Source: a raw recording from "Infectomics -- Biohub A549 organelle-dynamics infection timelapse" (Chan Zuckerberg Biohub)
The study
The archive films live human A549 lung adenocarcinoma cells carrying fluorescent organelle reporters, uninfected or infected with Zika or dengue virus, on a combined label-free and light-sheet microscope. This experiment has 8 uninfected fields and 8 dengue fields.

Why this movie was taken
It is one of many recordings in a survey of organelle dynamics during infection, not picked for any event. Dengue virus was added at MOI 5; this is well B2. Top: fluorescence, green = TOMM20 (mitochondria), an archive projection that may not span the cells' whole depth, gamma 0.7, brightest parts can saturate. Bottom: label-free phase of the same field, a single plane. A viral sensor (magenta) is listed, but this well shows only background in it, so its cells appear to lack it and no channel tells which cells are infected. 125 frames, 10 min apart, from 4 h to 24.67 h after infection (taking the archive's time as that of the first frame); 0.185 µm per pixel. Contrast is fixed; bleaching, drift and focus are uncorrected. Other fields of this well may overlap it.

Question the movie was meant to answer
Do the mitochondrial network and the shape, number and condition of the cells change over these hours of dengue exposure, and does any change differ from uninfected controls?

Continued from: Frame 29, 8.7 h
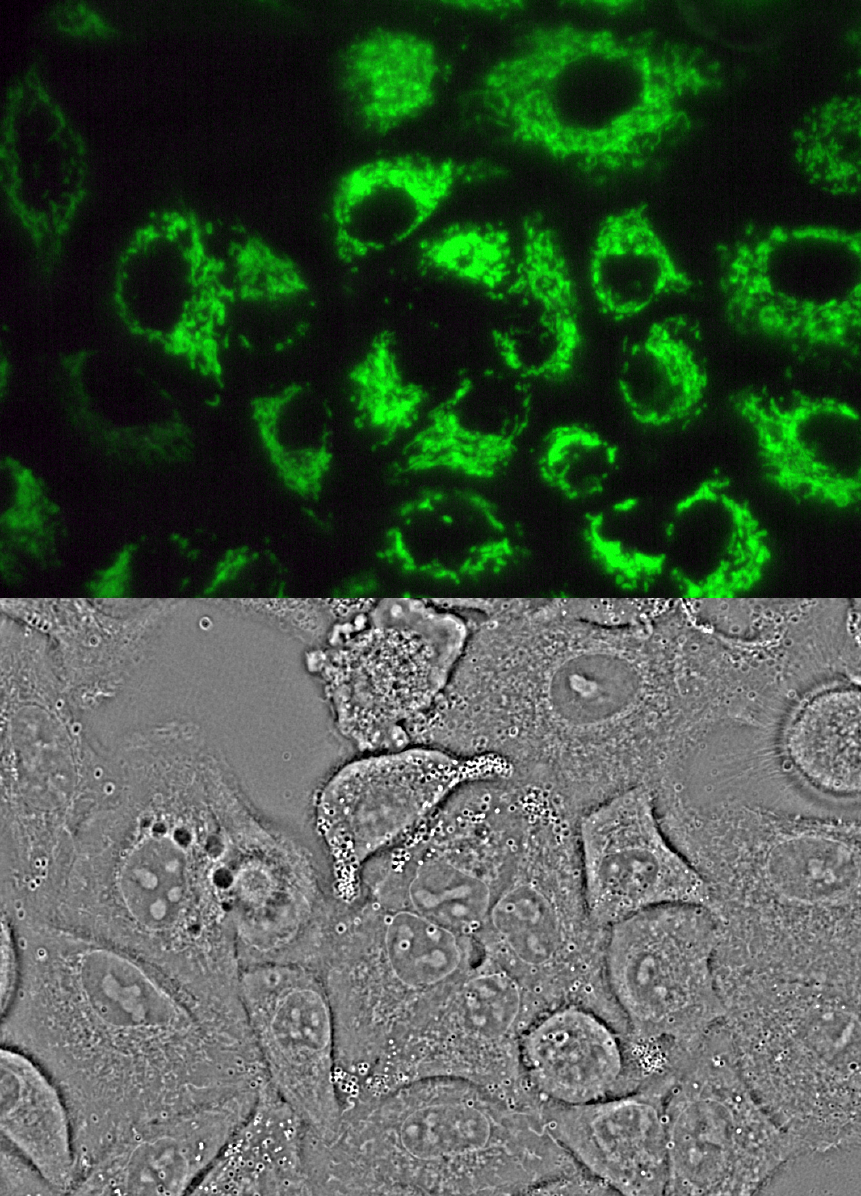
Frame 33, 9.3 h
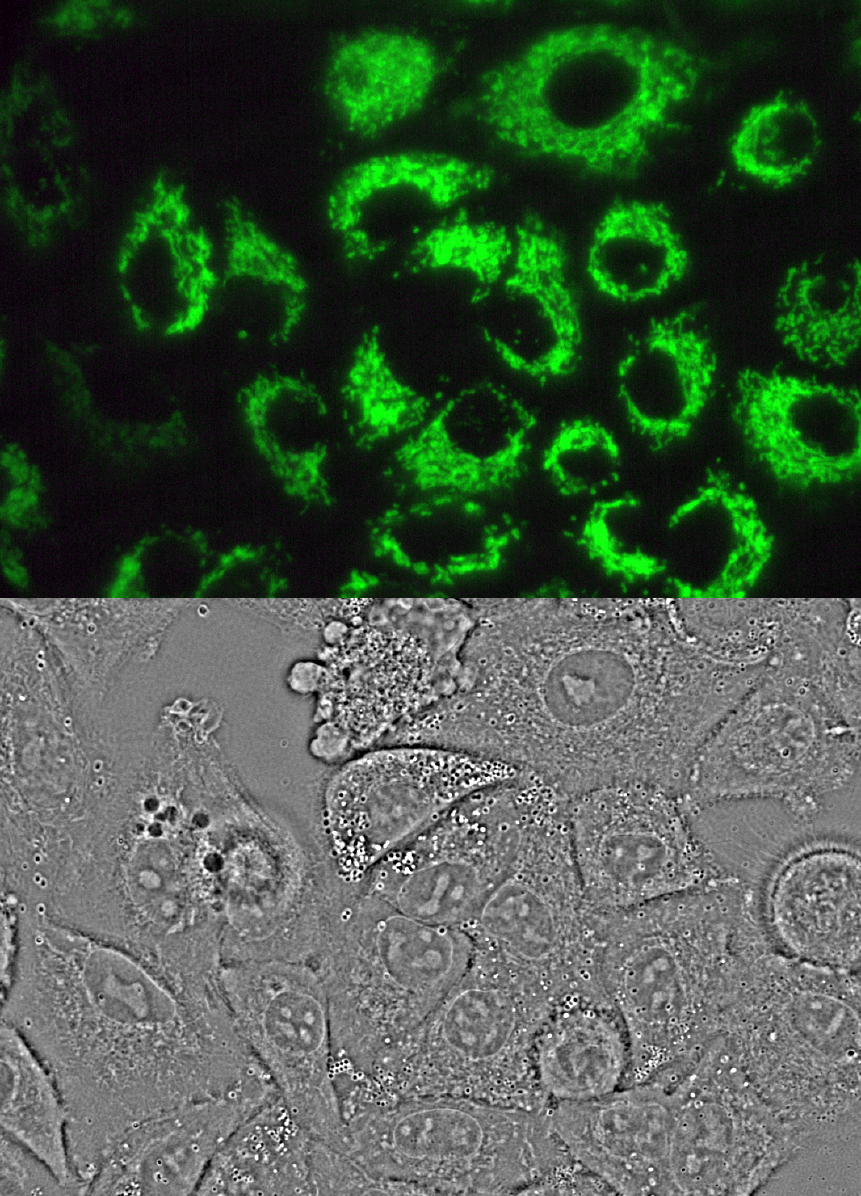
The right-margin cell completes mitosis, confirming the earlier reading. By 8.8 h one small, round daughter remains in view; its sister probably lies beyond the field edge. It becomes angular by 9.0 h and is flat with a visible nucleus by 9.3 h, as its scattered mitochondria gather around one side of that nucleus. The large cell below follows, pulling in its margins by 9.2 h and becoming spherical by 9.3 h. Its mitochondria lose their broad nuclear clearing and disperse as short pieces, so it is probably entering mitosis too, with no sign of a dengue-induced block.

The upper of the earlier daughters flattens again, its mitochondria forming an even ring around the nucleus. The slow sister among the later daughters stays compact.

The vacuolated cell grows a new ruffle into the gap from 9.0 h while its vacuoles cluster, which modestly supports macropinocytosis. The vesicle-packed cell retracts its granule-laden tail and broadens, and the blebbed cell inflates larger blebs, so both are still remodelling their cortex rather than collapsing.

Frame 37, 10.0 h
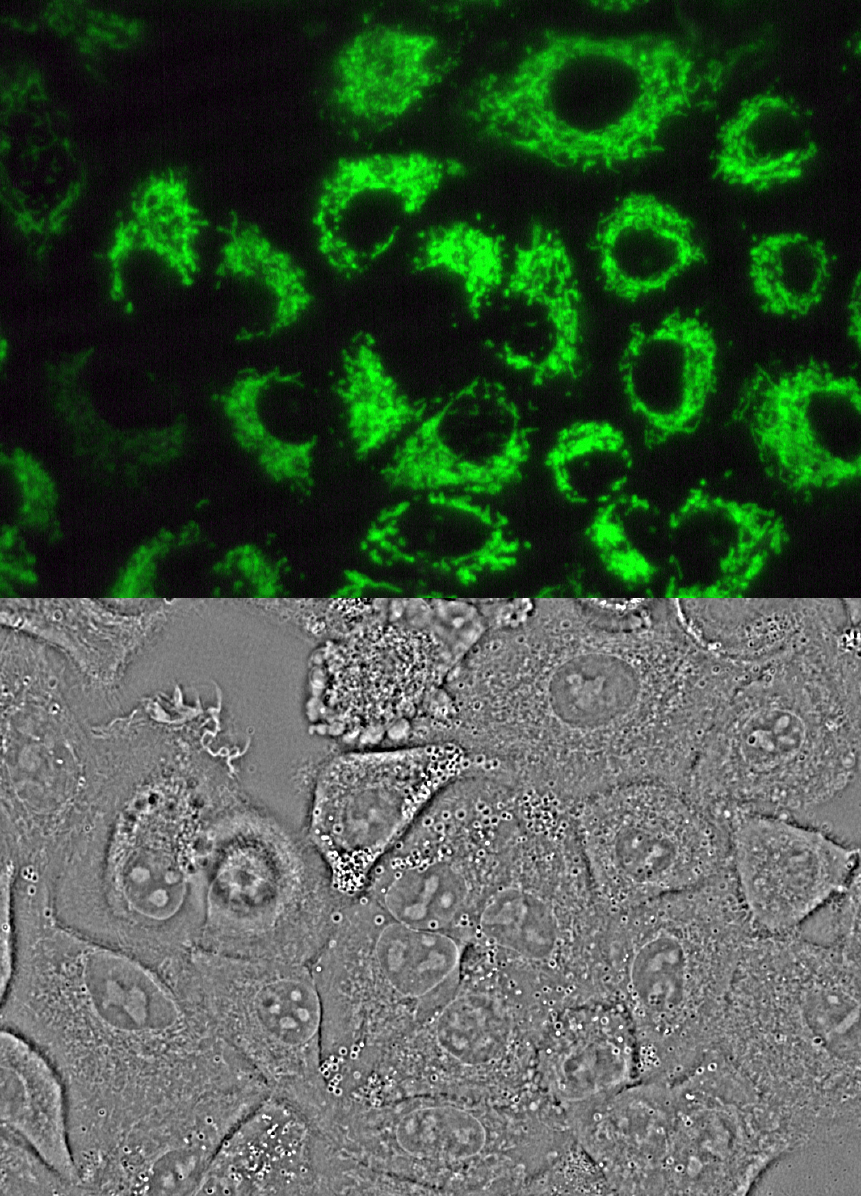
The lower right-margin cell completes mitosis, confirming the previous note. It is still spherical at 9.5 h and by 9.7 h has given way to a much smaller cell, its sister partly cut off by the field edge. Within 20 minutes the visible daughter becomes flat and angular, and its scattered mitochondria gather into a ring around a clearing, probably the re-forming nucleus. The first right-margin daughter now shows nucleoli and looser mitochondria, so it continues into interphase.

The slow sister finally flattens, mostly after 9.8 h, and its nucleus becomes distinct; its delay was therefore not an arrest.

The vacuolated cell extends longer, folded ruffles while its large dark vacuoles give way to smaller vesicles. Macropinosomes may be shrinking as they mature, though refocusing could contribute. Its mitochondrial ring becomes a cap on the ruffling side, suggesting polarisation toward the gap. Its neighbour still carries the ringed body.

The blebbed cell replaces large blebs with many small ones. Filaments sharpen again after the 9.7 h defocus, with no shared network change.

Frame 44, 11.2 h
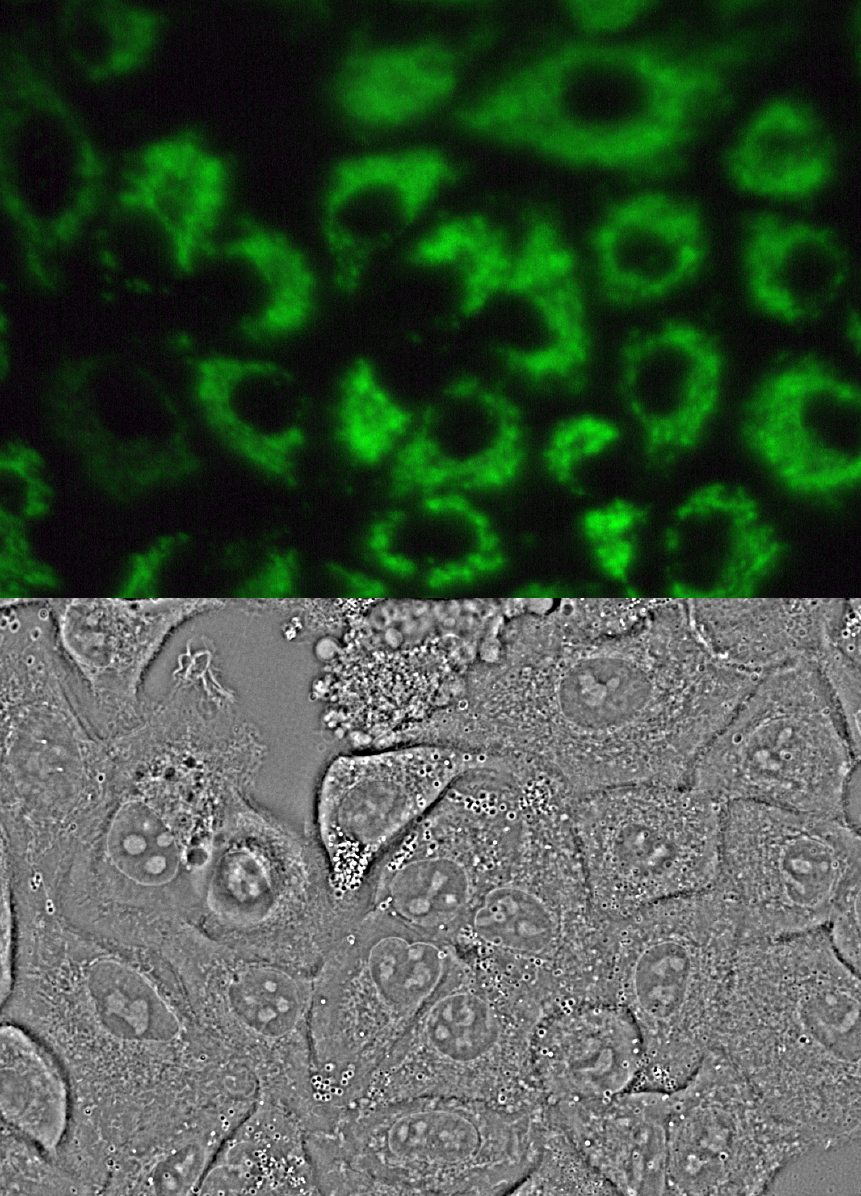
The sheet passes through a quieter interval: no new division is evident, and recent daughters continue into interphase. The second right-margin daughter loses its raised edges by about 10.3 h and then shows clear nucleoli, probably through renewed adhesion and ribosomal RNA synthesis. Its mitochondrial ring opens into a crescent away from the field edge, where its sister probably lies, echoing earlier daughters. Below the earlier pair, a small cell's ring also becomes a crescent and its neighbour's mitochondria bunch beside the nucleus, probably by microtubule transport.

The vacuolated cell keeps ruffling, its mitochondria still capped toward the gap. Its dark vacuoles reappear at 10.2–10.3 h, so focus explains part of their loss at 10.0 h, but the largest now cover only about half the area they did at 9.3 h, so real shrinkage or fission, as expected of maturing macropinosomes, is also likely.

The blebbed cell smooths by 10.3 h, then blebs strongly again from 10.7 h, so its cortex still cycles. Networks are resolved at 11.0 h; their blur at 11.2 h is defocus, not a dengue effect.

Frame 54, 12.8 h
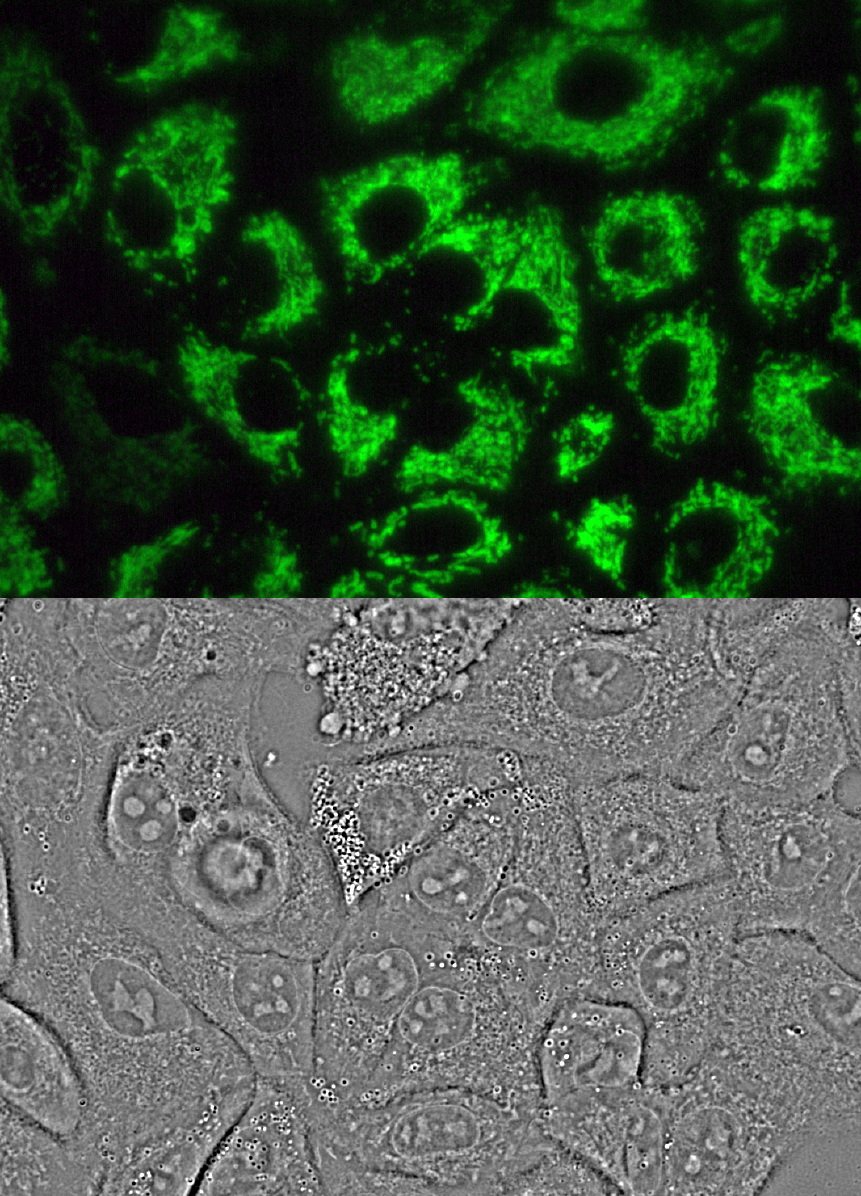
The sheet is closing its largest gap by crawling rather than by division. The upper-left cell loses its raised edges and flattens into the space, mainly after 11.7 h, and its mitochondria extend the same way, probably along microtubules. The vacuolated cell's ruffle folds strongly at 11.5 h and is gone by about 12.3 h, perhaps calmed by contact with that neighbour. Its mitochondrial cap then opens into a ring around the nucleus, so the gap-facing polarity was reversible. Dark vacuoles persist after ruffling stops, leaving macropinocytosis plausible but unproven.

In the close pair below the large central cell's daughters, the right-hand cell's mitochondrial ring opens into a crescent between 11.5 and 12.0 h, leaving mitochondria on the outer sides of both nuclei.

The vesicle-packed cell flattens and mitochondria surround its nucleus, further evidence against collapse. The neighbour with the ringed body spreads, and a clear halo widens around the body while mitochondria stay curved to one side of it, as a cell-in-cell vacuole would look, though a cell lying on top is not excluded. The blebbed cell still blebs, chiefly toward the gap. Networks remain filamentous, without abrupt shared fragmentation.

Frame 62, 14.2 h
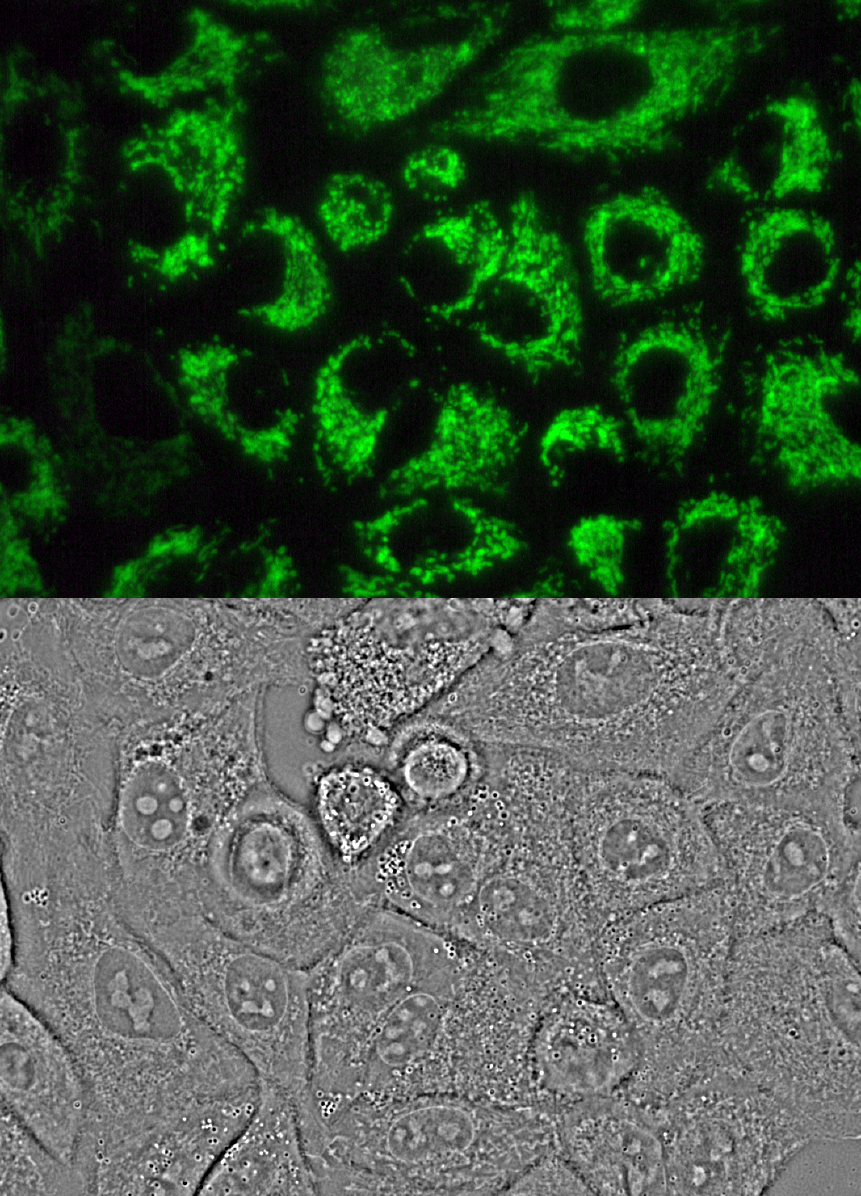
The vesicle-packed cell divides, so its earlier shape changes were not a path to death, and its heavy vesicle load did not block mitosis. It is still angular at 13.0 h, is spherical by 13.3 h and stays round until at least 13.7 h; two daughters are present by 14.0 h. During rounding its mitochondria lose their nuclear clearing and scatter as short pieces, as expected of nuclear-envelope breakdown and mitotic fission. Both daughters inherit mitochondria, but granules had clustered at one side of the sphere and the daughter nearer the gap now looks more granular, suggesting uneven vesicle inheritance. That daughter is becoming angular while its sister stays round.

The small cell below the central daughters, the slow sister of the 7.7 h division, loses its thick edges by about 13.3 h, and its mitochondrial ring becomes a crescent, so spreading again accompanies reorganisation around the nucleus. The blebbed cell extends larger blebs toward the gap.

Across the field, connected stretches of mitochondria are now about a quarter shorter than in the first four hours. Uninfected fields shorten by 12–27% over the same time, so this slow drift is not a dengue signature and may be partly dimming or crowding.

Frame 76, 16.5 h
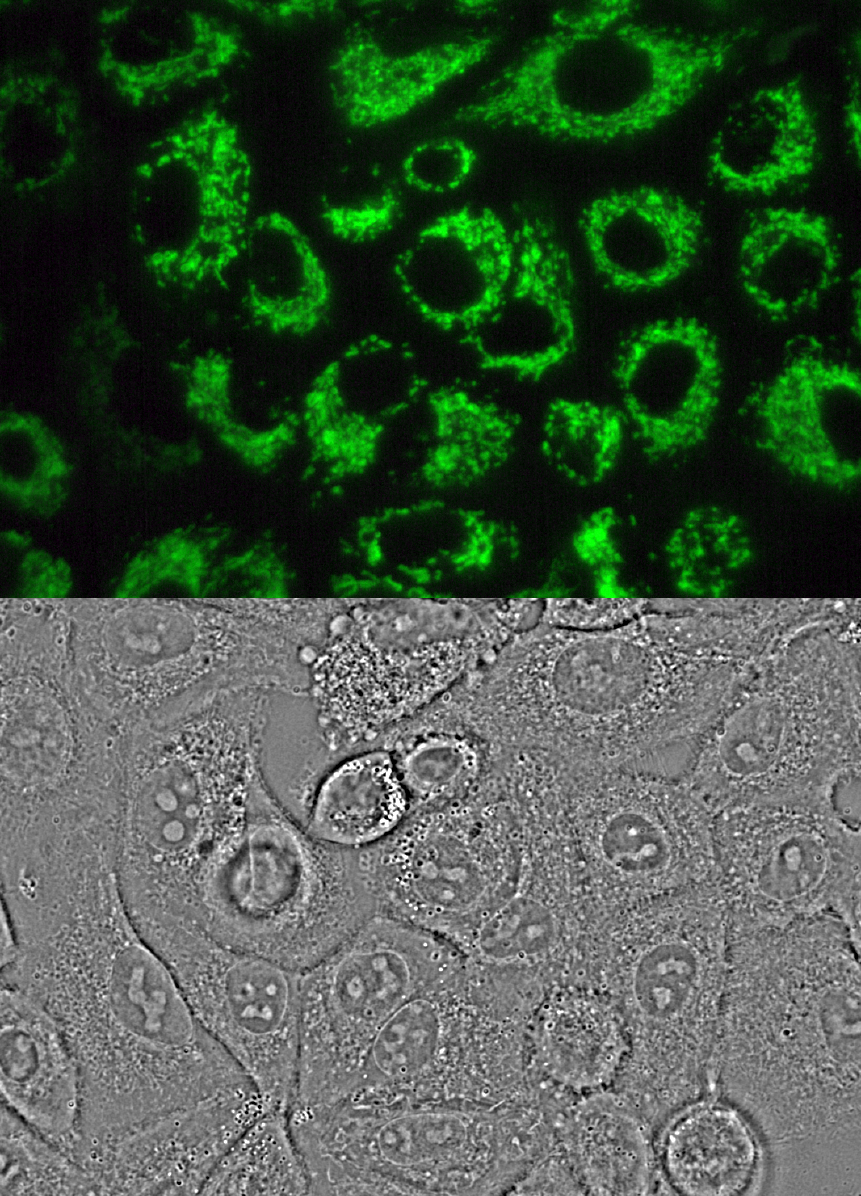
Another cell is probably entering mitosis, so proliferation continues at 16.5 h. The flat cell at the lower right margin keeps its nuclear clearing until 15.7 h, is round by 16.2 h and remains undivided. Its mitochondria lose the clearing and scatter as short pieces, matching earlier mitotic cells.

The vesicle-packed cell's daughters are slow to respread. The more granular one abandons its angular shape, rounds and blebs by 14.5 h, and becomes lens-shaped only at 16.5 h, its mitochondria gathered at one side. Its sister's mitochondria ring a clear, probably nuclear, centre. The slow daughter of the 7.7 h division, which had flattened, is rounding again by about 16 h with its nucleus still clear of mitochondria. Poor spreading could reflect crowding, vesicle load or stress, and need not be viral.

In the close pair, the left cell's crescent becomes a ring by 15.3 h while its neighbour's ring opens, more reversible packing. Networks look shorter and more punctate than in the first hours, in sharp frames on both sides of the 16.2 h defocus, so blur does not explain it; but uninfected fields shorten as much by this time, so dengue need not explain it either.

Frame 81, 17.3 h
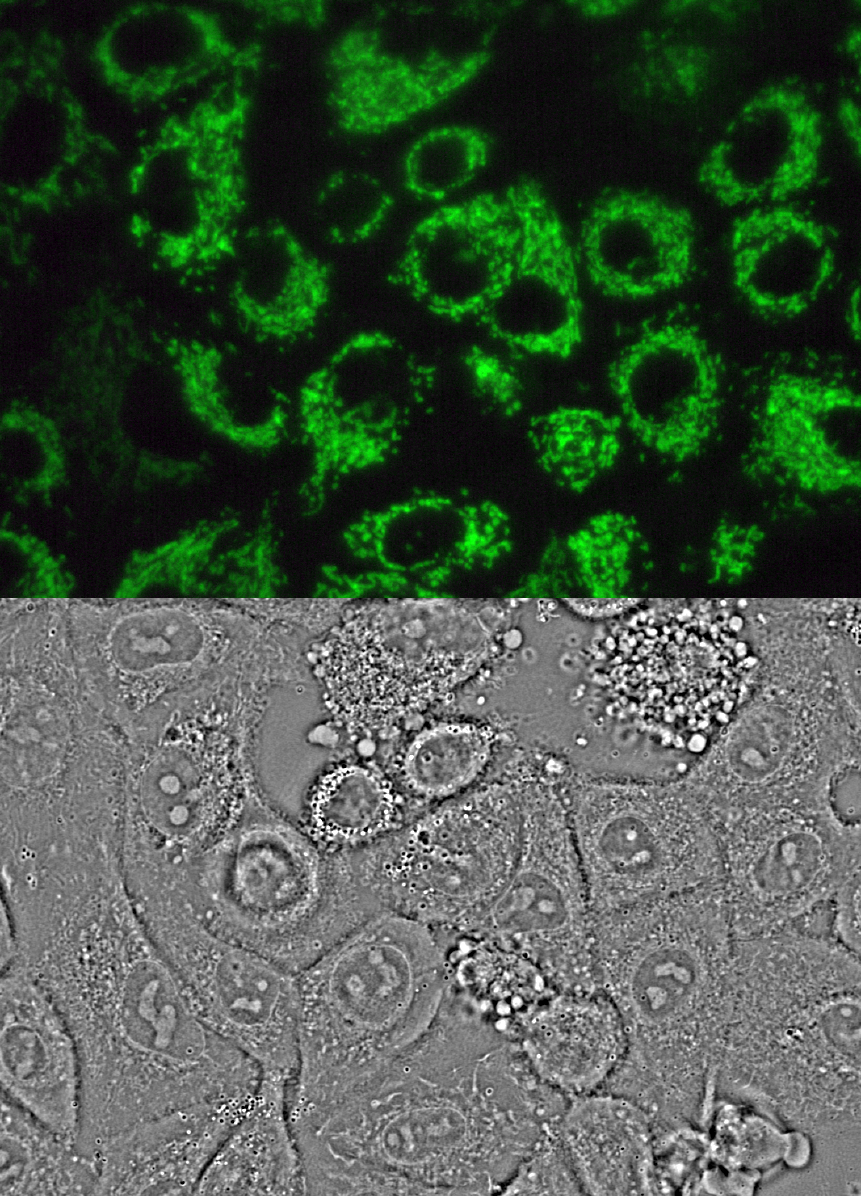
The sheet has begun to lose cells abruptly, the first clear shift from proliferation toward death. The large spread cell beside the long-blebbing cell keeps its nucleus and extended network until 16.7 h, then contracts within 10 minutes into a blebbed mass, opening a gap. The right-hand cell of the close pair does the same between 17.0 and 17.2 h, and shrinks to a compact remnant. Such sudden contraction and blebbing suggest apoptosis, in which caspase-cleaved ROCK1 drives actomyosin contraction [PMC8087448]. TOMM20 shows no obvious network breakdown beforehand; its later dimming in the larger cell could be protein loss or rounding out of focus.

The round mitotic cell stays undivided until 17.2 h, then becomes irregular lobes with bunched mitochondria: probably blebbing cytokinesis, as in the 7.7 h division, though death in mitosis remains possible. The slow daughter of that division is round and from 16.7 h its mitochondria cover its nuclear clearing, while its sister beside it rounds to an oval by 17.2 h. The more granular vesicle-packed daughter blebs again, while its sister spreads slightly.

Most survivors keep extended networks. Dengue could be killing cells: three uninfected fields filmed on the same schedule show no such collapse by this time, which argues against phototoxicity alone.

